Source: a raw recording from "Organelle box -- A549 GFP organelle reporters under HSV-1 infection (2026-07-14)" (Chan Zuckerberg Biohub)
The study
Live A549 human lung adenocarcinoma cells, each well carrying one GFP-tagged organelle marker, are left uninfected or given mCherry-tagged herpes simplex virus 1 (HSV-1) at MOI 3 and imaged on a spinning-disk confocal every 3 h.

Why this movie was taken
It is one field of many (32 infected, 18 uninfected with this marker), collected to follow organelles with and without virus; it was not chosen for what it shows. This well, D5, received virus. Four panels of one field: top left, GFP-PNPLA2, a lipid-droplet marker (maximum projection, which may not span the whole cell depth); top right, label-free phase, one plane; bottom left, the virus's mCherry, which fills infected cells, one plane; bottom right, Hoechst (DNA), one plane. Six frames, at 0, 3, 6, 9, 12 and 15 h after virus was added; 0.351 µm per pixel. Contrast is fixed, with gamma 0.7, and the brightest parts can saturate. Bleaching, drift and focus are not corrected. Cells can move, divide or detach unseen between frames.

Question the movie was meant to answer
After virus is added, do the GFP-PNPLA2 signal, cell shape, viral mCherry and Hoechst-stained nuclei change over 15 h, and if so when and in which cells?

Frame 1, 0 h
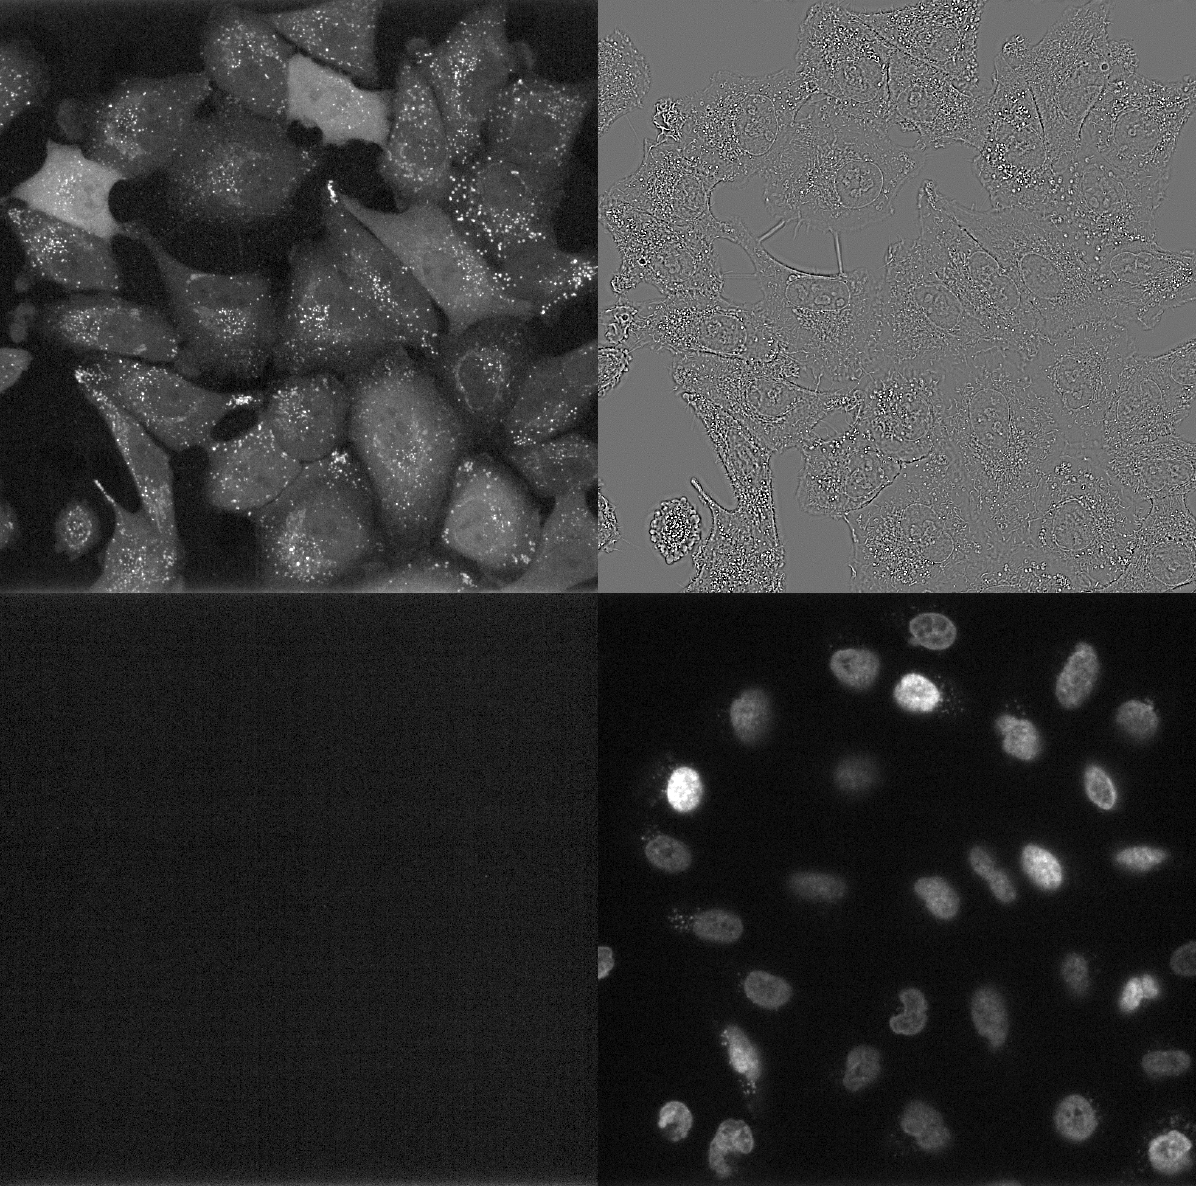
These A549 cells, an epithelial line from a lung adenocarcinoma, store fatty acids as triglyceride in lipid droplets, and PNPLA2 (ATGL) is the lipase that starts releasing them at the droplet surface. GFP-PNPLA2 therefore reports where the enzyme sits, on droplets or in a diffuse pool, rather than how active it is. HSV-1 is known to deliver its genome to the nucleus, express genes in a timed cascade and replicate its DNA there, displacing host chromatin. At MOI 3, roughly 95% of cells should receive at least one infectious particle if infection is random. The experiment asks whether lipid handling, cell shape and nuclei change as this programme runs.

At 0 h no cell has detectable viral mCherry, as expected before the virus has made its proteins; this does not show which cells have taken up virus. Most cells are flat, spread and in contact with neighbours, with a few thin protrusions, while one at the lower left is already rounded. PNPLA2 marks many puncta, clustered near the nucleus in some cells and toward the edge in others, over a diffuse pool that is much stronger in a few cells, probably from uneven expression. Nuclei are mostly oval with textured chromatin, but several are lobed or indented, and Hoechst brightness varies, so these differences precede visible infection.

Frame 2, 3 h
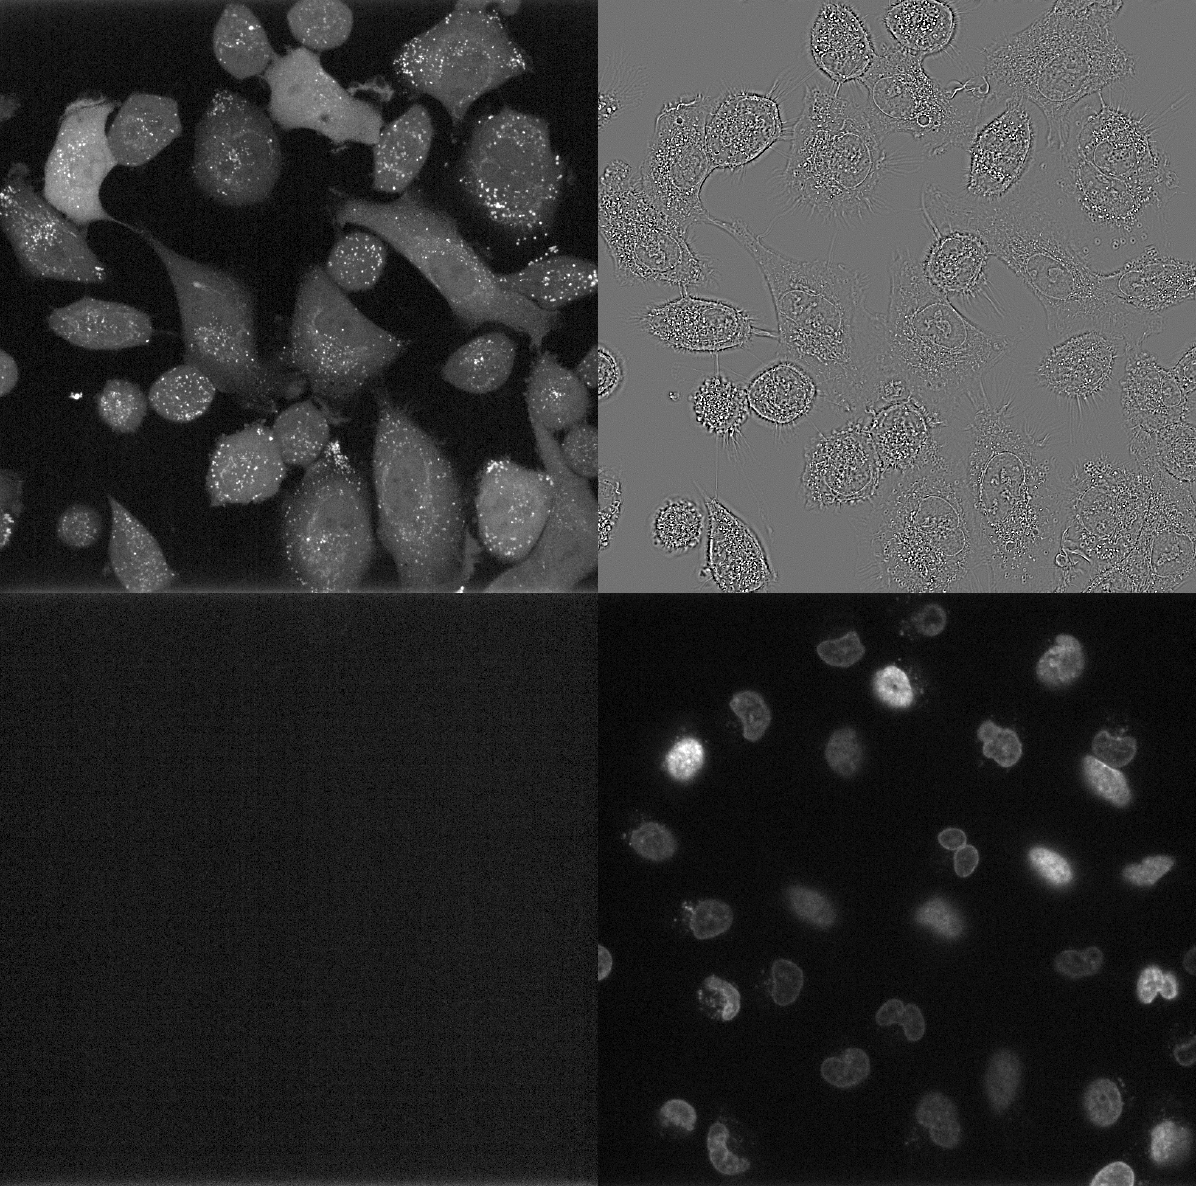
The cells have pulled in their edges and many have rounded up, opening gaps across what was a nearly continuous sheet: the area they cover has dropped from about two thirds of the field to under half. Thin fibres now radiate from the shrunken bodies in phase, as expected when a cell retracts while some adhesions hold; others remain spread or elongated, so the response is uneven. Two uninfected fields imaged on the same schedule did the opposite and spread further over these 3 h, so imaging stress alone is a poor explanation and an effect of the virus inoculum is more likely. In other cells the immediate-early protein ICP0 later dismantles microtubules (PMC2882321), one possible route to shape loss that nothing here reports. Viral mCherry is absent from nearly all cells; only one rounded cell at the top edge is barely above background, so retraction runs ahead of the reporter.

PNPLA2 puncta persist but are spread throughout many rounded cells rather than clustered, probably because the shrinking cytoplasm repacks the droplets. Brighter diffuse signal in some rounded cells may simply reflect their greater thickness, not more enzyme.

Several nuclei are smaller or more deeply lobed, and about a fifth have a pale interior with a Hoechst-bright rim, which almost no nucleus shows in the uninfected fields. This could be early chromatin displacement, but rounding also deforms nuclei and shifts them relative to the single focal plane.

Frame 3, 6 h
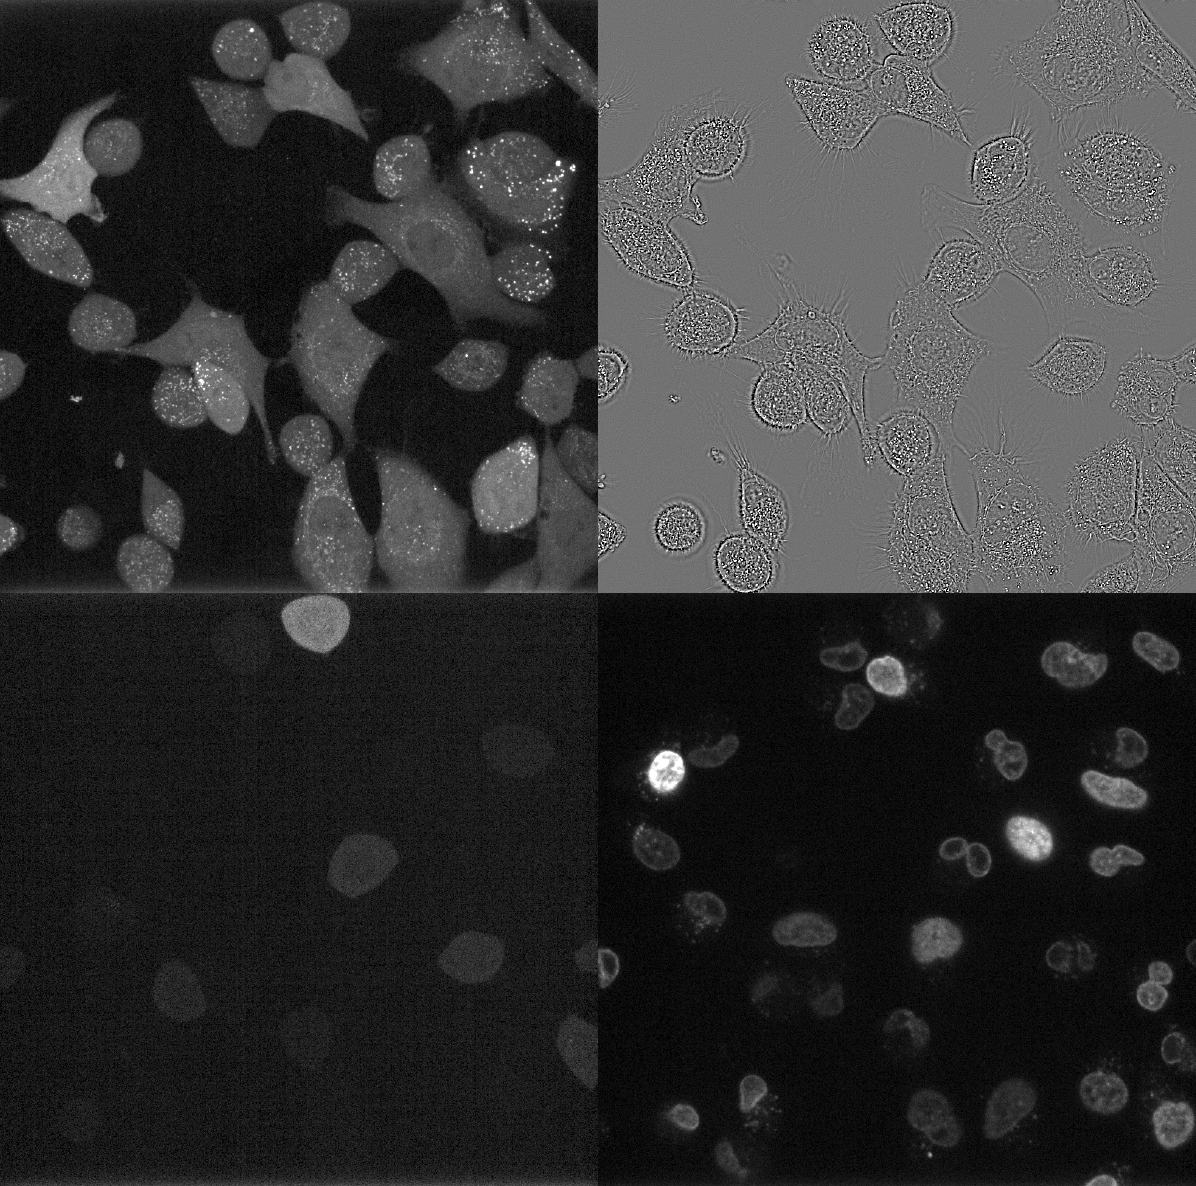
Viral gene expression has now reached clearly detectable levels in about a third of the cells. One rounded cell at the top, the one barely above background at 3 h, is far ahead, a few are moderate and several barely exceed background, so infection is running on different clocks, probably reflecting genome dose, entry time and host state; in other HSV-1 infections onset varies by more than 3 h between cells (PMC5671993). Cells without mCherry may simply be earlier in infection.

Most mCherry-positive cells are compact or rounded, and several had already rounded by 3 h, whereas most spread or stellate cells remain negative. This strengthens the reading that rounding is an early viral effect preceding visible mCherry, and the uninfected fields, which keep spreading, weaken the case for imaging stress, although thick cells also gather more signal.

Several positive cells have lobed, pale nuclei with a Hoechst-bright rim, while many spread negative cells keep textured chromatin. That fits replication compartments pushing host chromatin outward, though these nuclei were already unusual at 3 h.

PNPLA2 puncta persist in both groups, but the cells now show roughly 40% fewer of them than at 0 h, against about 15-20% fewer in two uninfected fields. The loss is not confined to mCherry-positive cells. Droplets may be shrinking, or the enzyme leaving them, but rounding also crowds droplets together in projection and could hide some.

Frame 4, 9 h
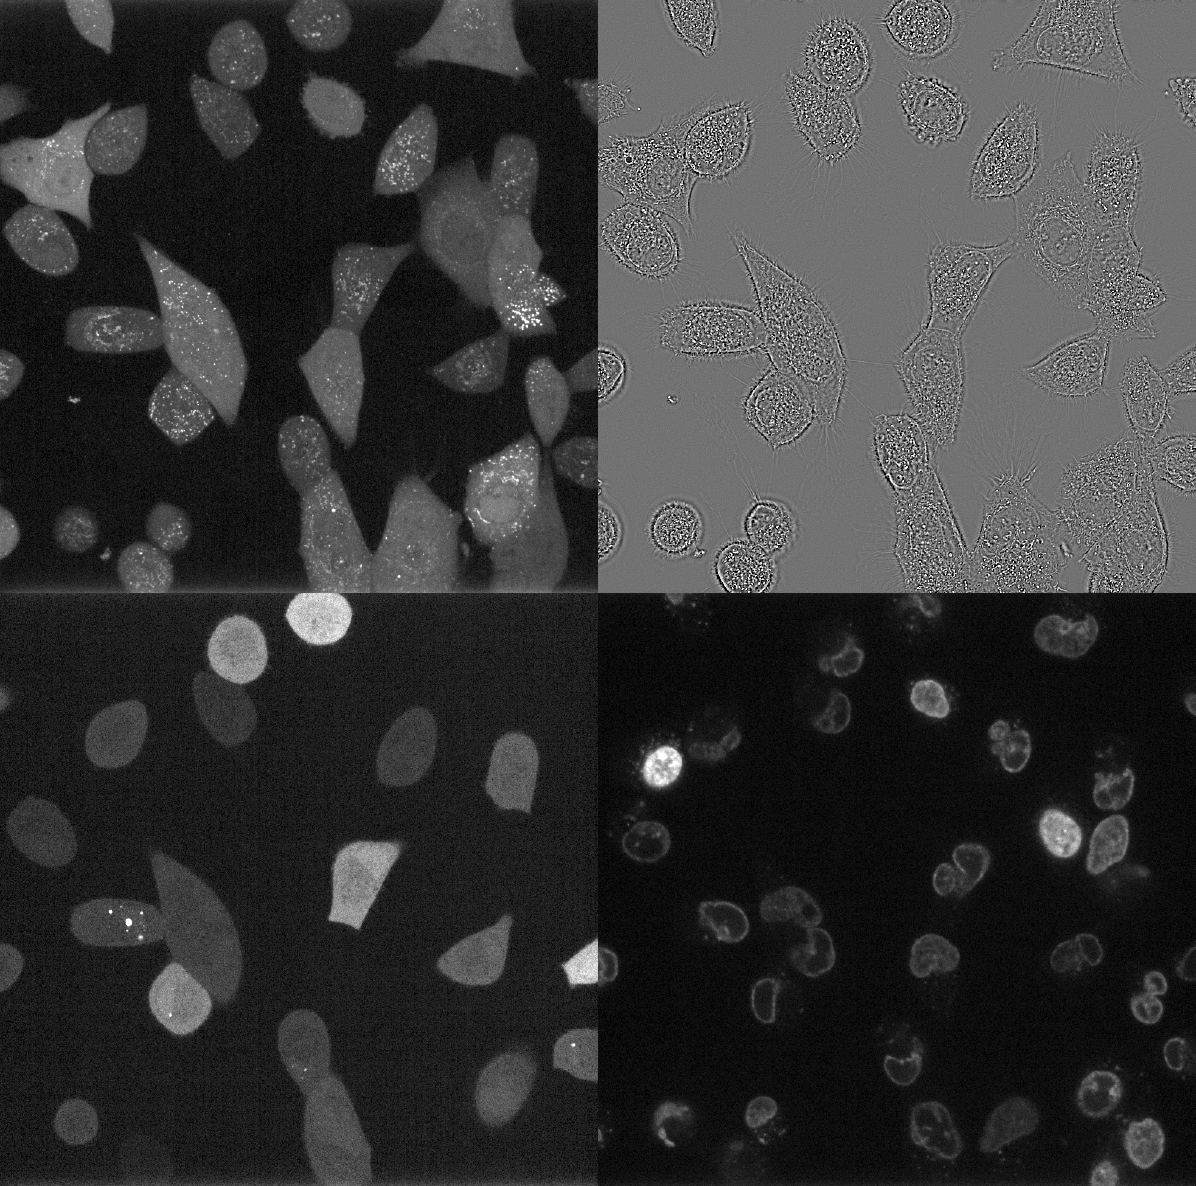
Infection has advanced unevenly: over half the cells now carry viral mCherry, and most cells positive at 6 h have brightened, as expected as viral protein accumulates. The late risers show that many mCherry-negative cells were only earlier in the programme. A few positive cells also hold bright mCherry puncta, perhaps viral protein aggregates or lysosomal mCherry.

Two cells have probably fused. A stellate cell and a rounded neighbour with brighter PNPLA2 overlapped at 6 h, both without mCherry; in their place is one large elongated body with two nuclei. Diffuse PNPLA2 is even along it, at a level between the two earlier cells, and mCherry is even too, as mixed cytoplasm would be. HSV-1 glycoprotein B can drive cell-cell fusion (PMC10892784), but no membrane marker confirms it here.

Nuclear state now tracks mCherry better. Many positive cells have pale nuclei with a Hoechst-bright rim, whereas the brightest, evenly textured nuclei belong to negative cells. This supports viral replication compartments displacing chromatin, though DNA content and focus also matter.

Several formerly round cells have become oval, pointed or polygonal while gaining mCherry, and one spindle-shaped negative cell at the lower left has rounded. Rounding is therefore partly reversible and a cell's shape does not report its stage, even though the cells as a whole cover less of the dish than before.

PNPLA2 puncta persist in weakly and strongly positive cells, so rising viral expression has not abolished the lipase's punctate localization. One spread, mCherry-negative cell at the top has lost most of its puncta and become diffuse, so loss does not require visible viral expression.

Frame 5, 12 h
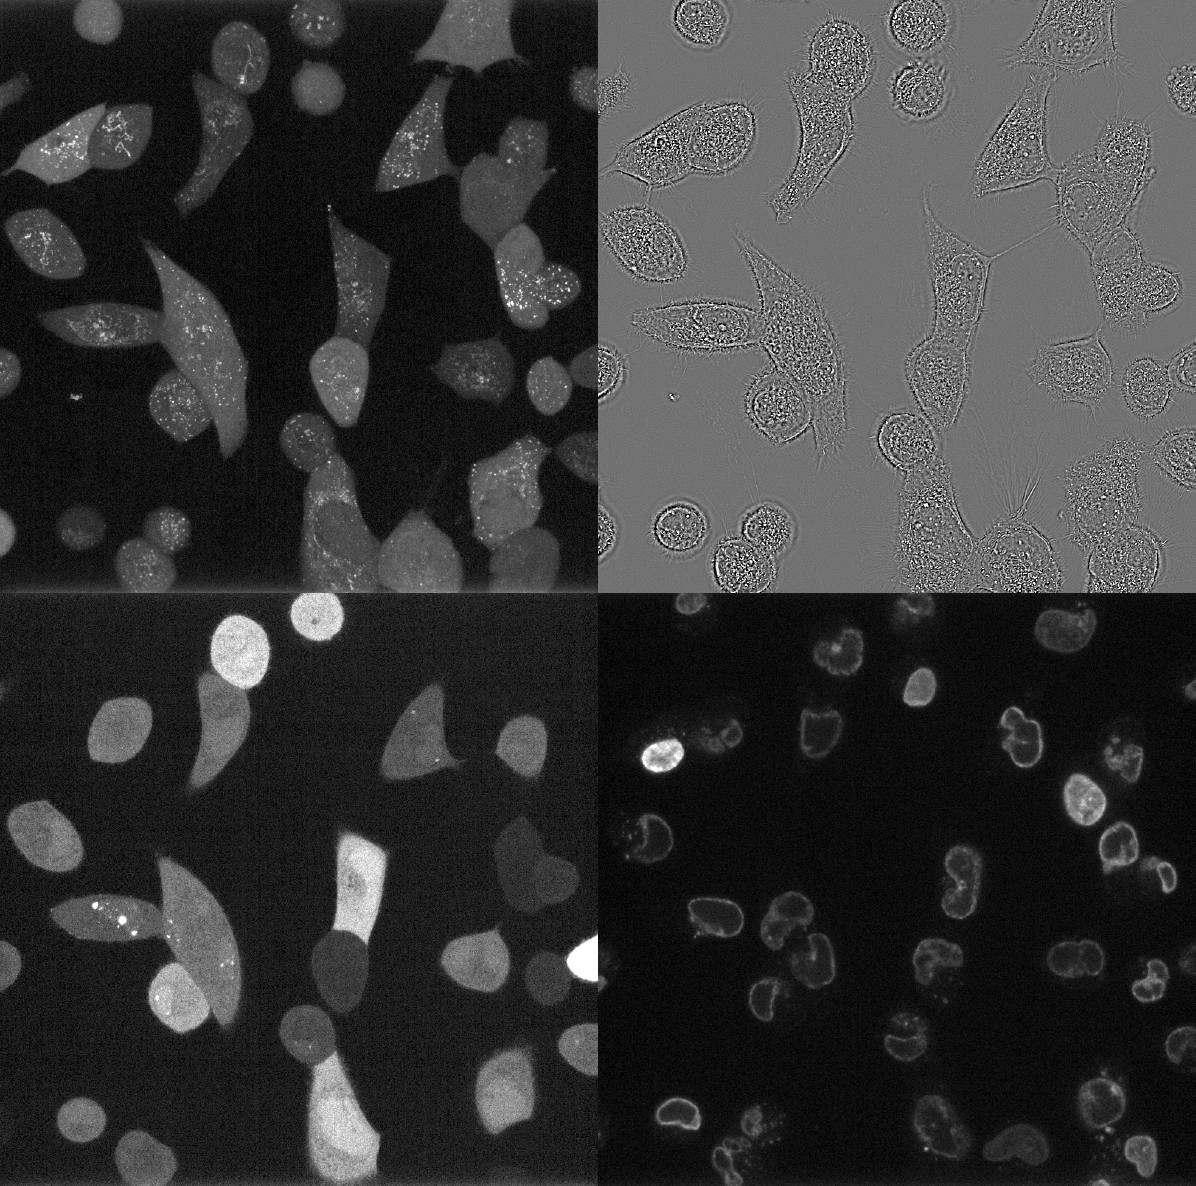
Infection has moved into a high-output phase: most mCherry-positive cells have brightened, and several previously negative cells are now faintly positive, leaving only a minority without signal. Output differs as well as onset: two touching cells near the bottom were similarly dim at 9 h, but one is now among the brightest while its rounded neighbour has barely changed. This may reflect different progress into late gene expression.

One cell in the right-hand cluster links the nuclear and viral changes. As mCherry became detectable, its evenly stained nucleus became pale with a Hoechst-bright rim, as expected if replication compartments push chromatin outward. Evenly filled nuclei persist mainly in negative cells.

PNPLA2 now forms brighter chains or branched clusters in several positive cells. Two uninfected fields at the same hour show separate droplets, edge clusters and faint strands around the nucleus but no such bright chains, so the pattern is probably tied to infection. Droplets may be clustering, or the enzyme may be on other membranes. Shape still changes both ways, with some positive cells elongating and others rounding.

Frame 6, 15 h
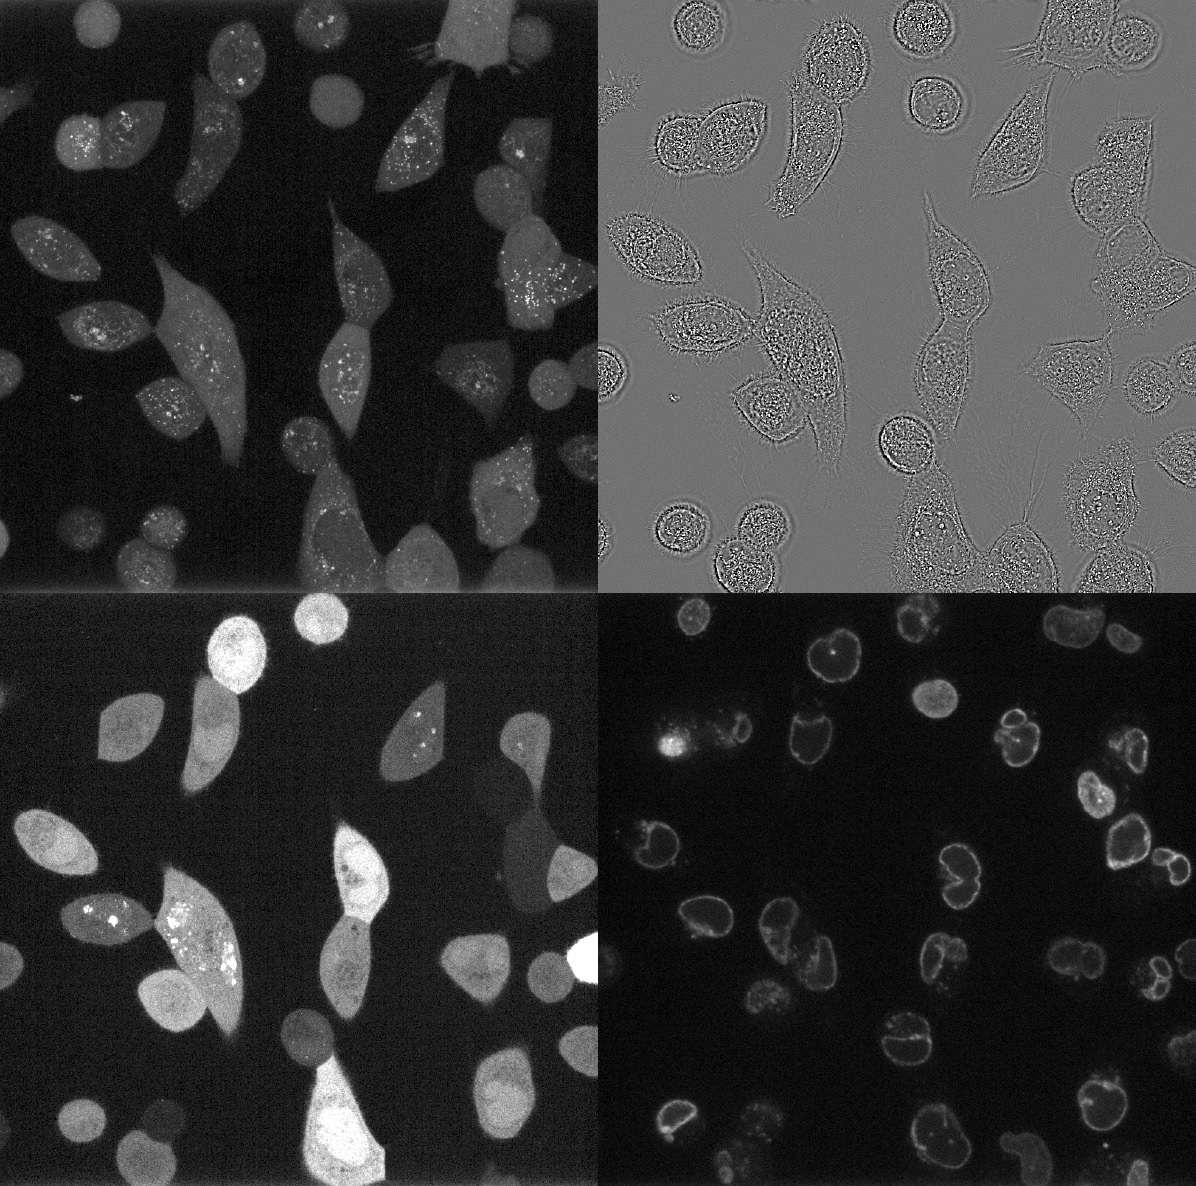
Infected nuclei are being remodelled further as viral output rises. Many mCherry-positive cells now have rounder nuclei with pale interiors and a thin Hoechst-bright rim, and some are crossed by Hoechst-bright septa. This fits replication compartments enlarging and merging, squeezing host chromatin to the edge and between them. mCherry is brighter over the nucleus than the nearby cytoplasm in about two thirds of positive cells, up from under half at 9 h, either from nuclear accumulation or because organelles exclude it elsewhere.

Infection clocks remain uneven: the lower cell of the central pair brightened strongly, of two equally dim touching cells on the right only one rose, and a few cells have only now become faintly positive. The large elongated cell with two nuclei went from a few mCherry puncta to many clusters, perhaps aggregates or lysosomal mCherry. One mCherry-negative cell rounded as its nucleus became compact and blurred, so death, mitosis or defocus are all possible.

PNPLA2 chains at 12 h have largely given way to separate puncta or compact clusters, so the droplets or membranes they marked may have either dispersed or condensed. Diffuse PNPLA2 has also dimmed, by about a fifth across the cells since 9 h, while it held steady in two uninfected fields. Viral shutoff of host protein synthesis could stop the marker being replaced, though cell shape also affects the projected signal.

